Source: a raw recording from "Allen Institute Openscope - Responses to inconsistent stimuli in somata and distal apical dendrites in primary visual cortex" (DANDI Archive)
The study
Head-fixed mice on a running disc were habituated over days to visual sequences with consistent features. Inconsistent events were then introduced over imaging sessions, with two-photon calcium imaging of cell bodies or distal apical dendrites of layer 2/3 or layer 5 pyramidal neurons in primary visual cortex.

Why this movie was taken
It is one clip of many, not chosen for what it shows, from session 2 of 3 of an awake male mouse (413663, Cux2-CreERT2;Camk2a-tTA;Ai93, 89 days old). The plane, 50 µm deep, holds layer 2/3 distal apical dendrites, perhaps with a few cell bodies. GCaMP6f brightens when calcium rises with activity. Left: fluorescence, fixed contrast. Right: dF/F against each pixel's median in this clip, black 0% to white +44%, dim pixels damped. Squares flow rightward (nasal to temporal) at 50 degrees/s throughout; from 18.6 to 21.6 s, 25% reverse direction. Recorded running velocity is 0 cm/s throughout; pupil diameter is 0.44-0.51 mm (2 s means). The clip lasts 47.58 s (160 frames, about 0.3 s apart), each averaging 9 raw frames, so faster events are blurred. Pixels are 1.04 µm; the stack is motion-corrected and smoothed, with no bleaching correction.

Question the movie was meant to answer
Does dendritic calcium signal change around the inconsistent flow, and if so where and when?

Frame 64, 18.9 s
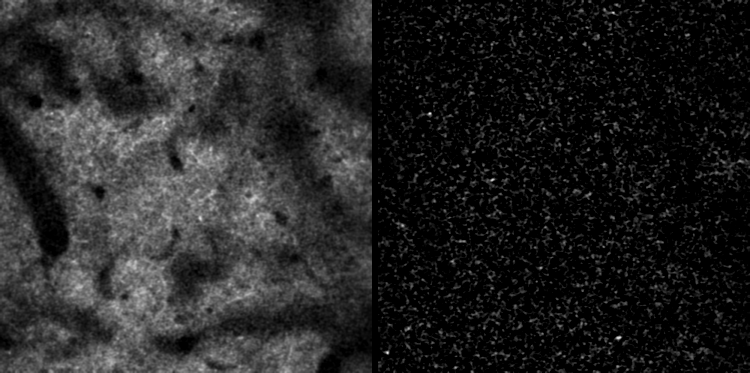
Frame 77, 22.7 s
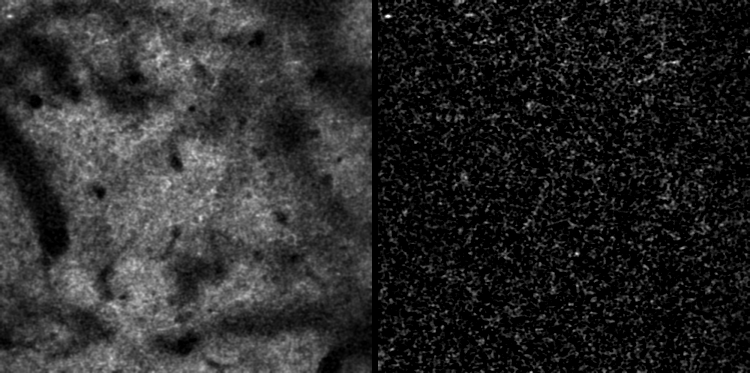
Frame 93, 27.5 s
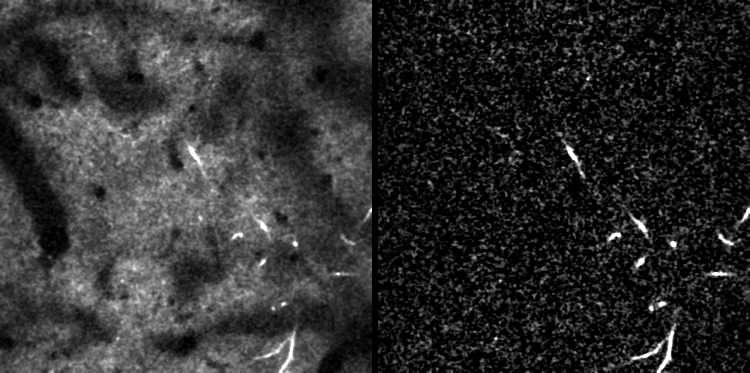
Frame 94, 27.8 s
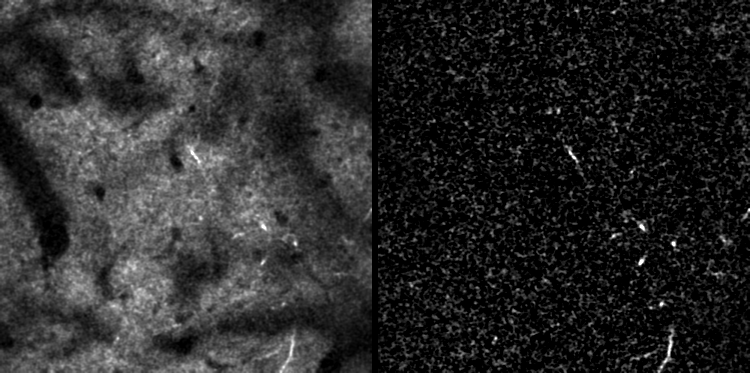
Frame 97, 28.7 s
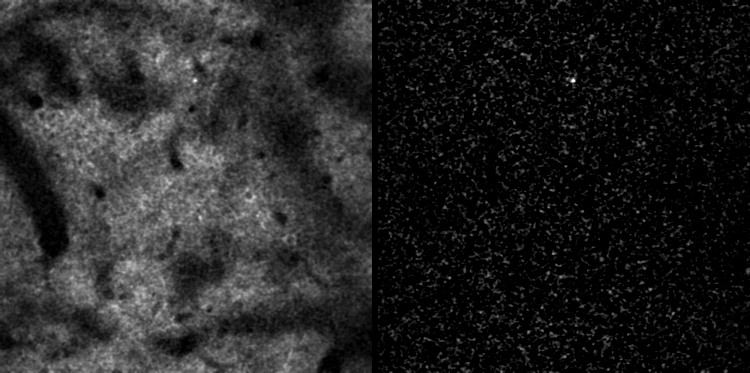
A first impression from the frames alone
The scattered event at 16.2 s looks like three sets superposed, each returning later without the others. Sites active together at 16.2 s reappear apart. The mid-field segment and a spot about 60 µm from it return in the same places at 32.6 s, the second site brighter and with neighbours. The lower mid-field spot returns at 36.5 s. The spot below the large vessel and the lower-margin pieces return at 45.5 s. The last match is in the notes; the first two are not. This suggests that a wide coordinated event is sometimes several neurons or inputs coinciding, not one large tuft, so active area alone would misjudge a mismatch response. Alternatives are variable invasion of one tuft or chance overlap of sites.

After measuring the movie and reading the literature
A scattered flash mixes independently recurring dendrite groups
One scattered burst of dendritic calcium in mouse visual cortex was at least three small groups of sites lighting up together, each of which later returned mostly without the others; two of the three groups also recurred the day before, and whether the groups belong to different neurons was not tested.

What is not settled comes first. Whether these sites belong to different neurons could not be tested: no structural volume joins the branches, and only 47.6 s of each session was available. Some results also count against clean separation, listed below.

In this awake, stationary mouse, scattered pieces of layer 1 dendrite brighten briefly. At 16.2 s eleven peaks appear in one frame, seven of which form the three groups proposed. All three groups (3 of 3) return later with no site of another group above z 5. The mid-field segment and its partner 58 µm away return at 32.6 s, brighter and with neighbours. The lower spot returns at 36.5 s together with a left-edge site that the reader missed. The spot below the vessel and its margin pieces return at 45.5 s. Positions agree to about a pixel; residual motion is at most 0.3 px; random translation gives p at most 0.00045.

The independent test was the previous day's recording of the same field. Two of three groups repeat there (r = 0.58 and 0.57, p = 0.0016 and 0.0006). The lower pair does not.

Against the reading: the vessel spot fires without its margin pieces in 2 of 4 events; on the previous day the mid-field partner fires with the segment in only 2 of 5 events; the vessel spot rises with the mid-field pair once that day; and lower and vessel groups correlate weakly then (r = 0.20, p = 0.013). Visible arbors also recur with changing site lists.

One tuft invaded to graded depth is unlikely, since each group returns brightly while the others stay low. Separate branches of one cell remain possible: slice work shows such branches (PMC8979587), and the dataset's authors suspect independent segments of the same neurons, though independent events were rare in layer 2/3 dendrites of motor cortex (PMC6821494). I put different neurons at about 60%.

The overlap looks like chance: seven frames hold three or more groups against 5.4 expected (p = 0.30), with p from 0.05 to 0.67 over five settings. A stable excess appears in one other movie of five.

Processing matters. Each frame averages nine raw frames, so events up to 0.3 s apart look simultaneous; the groups' staggered frames suggest this contributes to the single wide event. A single plane hides connections. Smoothing and the clip median cannot create returns at the same pixels. A short excerpt can miss later joint events, so 'without the others' holds for this clip only.

Nearest work is PMC7001879, which states the same ambiguity. What remains new is a worked example, and its consequence for mismatch responses was not tested.

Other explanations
1. Separately active branches of one neuron, about 25%. For: layer 2/3 branches can lack spike-evoked calcium in slices (PMC8979587); visible arbors in this movie also recur with changing site lists (19-79% shared); A-C and B-C overlaps on the previous day. Against: non-nested returns; independent events rare in layer 2/3 dendrites of motor cortex (PMC6821494); branch-specific events under 3% in V1 layer 5 tufts (PMC6974354), a different cell type.
2. Shared drive recruiting several neurons together, about 15%, compatible with different neurons. For: rec_15962848 has more frames with three or more groups than chance (p = 0.000-0.09 over five settings). Against: 4 of 5 other movies show no stable excess (rec_15962881: p = 0.11-0.54), and there is no global rise here at 16.2 s. The earlier four-group p = 0.014 in rec_15962881 was not rechecked.
3. Boutons or spines for round spots A2 and C: not excluded; does not affect the grouping.
4. Noise or chance site match: rejected for A and C (p at most 0.00025 here, repeated on another day); weaker for B-E, one return only, not repeated.
5. Motion, focus, display or saturation: rejected; seen in the fluorescence panel.
Probabilities overlap and do not sum to 100%.

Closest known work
Nearest: PMC7001879 (opened, passages): layer 1 dendrites demixed by NMF, stating that two putative trees may be one neuron and one may be two synchronized neurons. Same ambiguity; barrel cortex. Left as new here: only a worked example of one event, with two of its groups followed across a day.
PMC6974354 (opened, passages): V1 layer 5 tufts, branches of one neuron r = 0.92, another neuron's branch 0.13 in an example. Same grouping logic, with reconstructed cells. Our within-group r (0.25-0.58) is far below 0.92; noise and 0.3 s averaging may account for it, untested.
PMC6821494 (opened, passages): layer 2/3 and 5 dendrites in motor cortex, most transients global.
PMC8979587 (opened, passages): branch-specific lack of spike calcium in layer 2/3 cells.
PMC10192216, PMC10860604 (opened, passages): the same dataset.
PMC10515957 (not opened, abstract only): demixing dense signals.
PMC11677229 (opened; find words had no match, not used).

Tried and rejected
Permuting peaks across frames as a null: not specific to frame 55; in rec_15962839 and 851 it showed no excess. Site-list overlap of visible arbors as a one-tuft control: also incomplete, so overlap fraction cannot tell neurons from branches. Search for a population surge at 16.2 s: none. Composite rule: frame 55 passes at all four settings tried (16-36 frames pass), but the number of runs depends on how adjacent frames are merged (18 in a check, 14 in a check for main), and it fails in the two busiest movies. A first registration attempt failed on a software argument. All-frames between-group correlations in main are positive (0.16-0.23, p = 0.02-0.03) and vanish without frames 53-58: they come from the one event under study. Mismatch consequence untested: one flow reversal in the clip; in it the only listed crossing is A2 at 4.1 (frame 67).

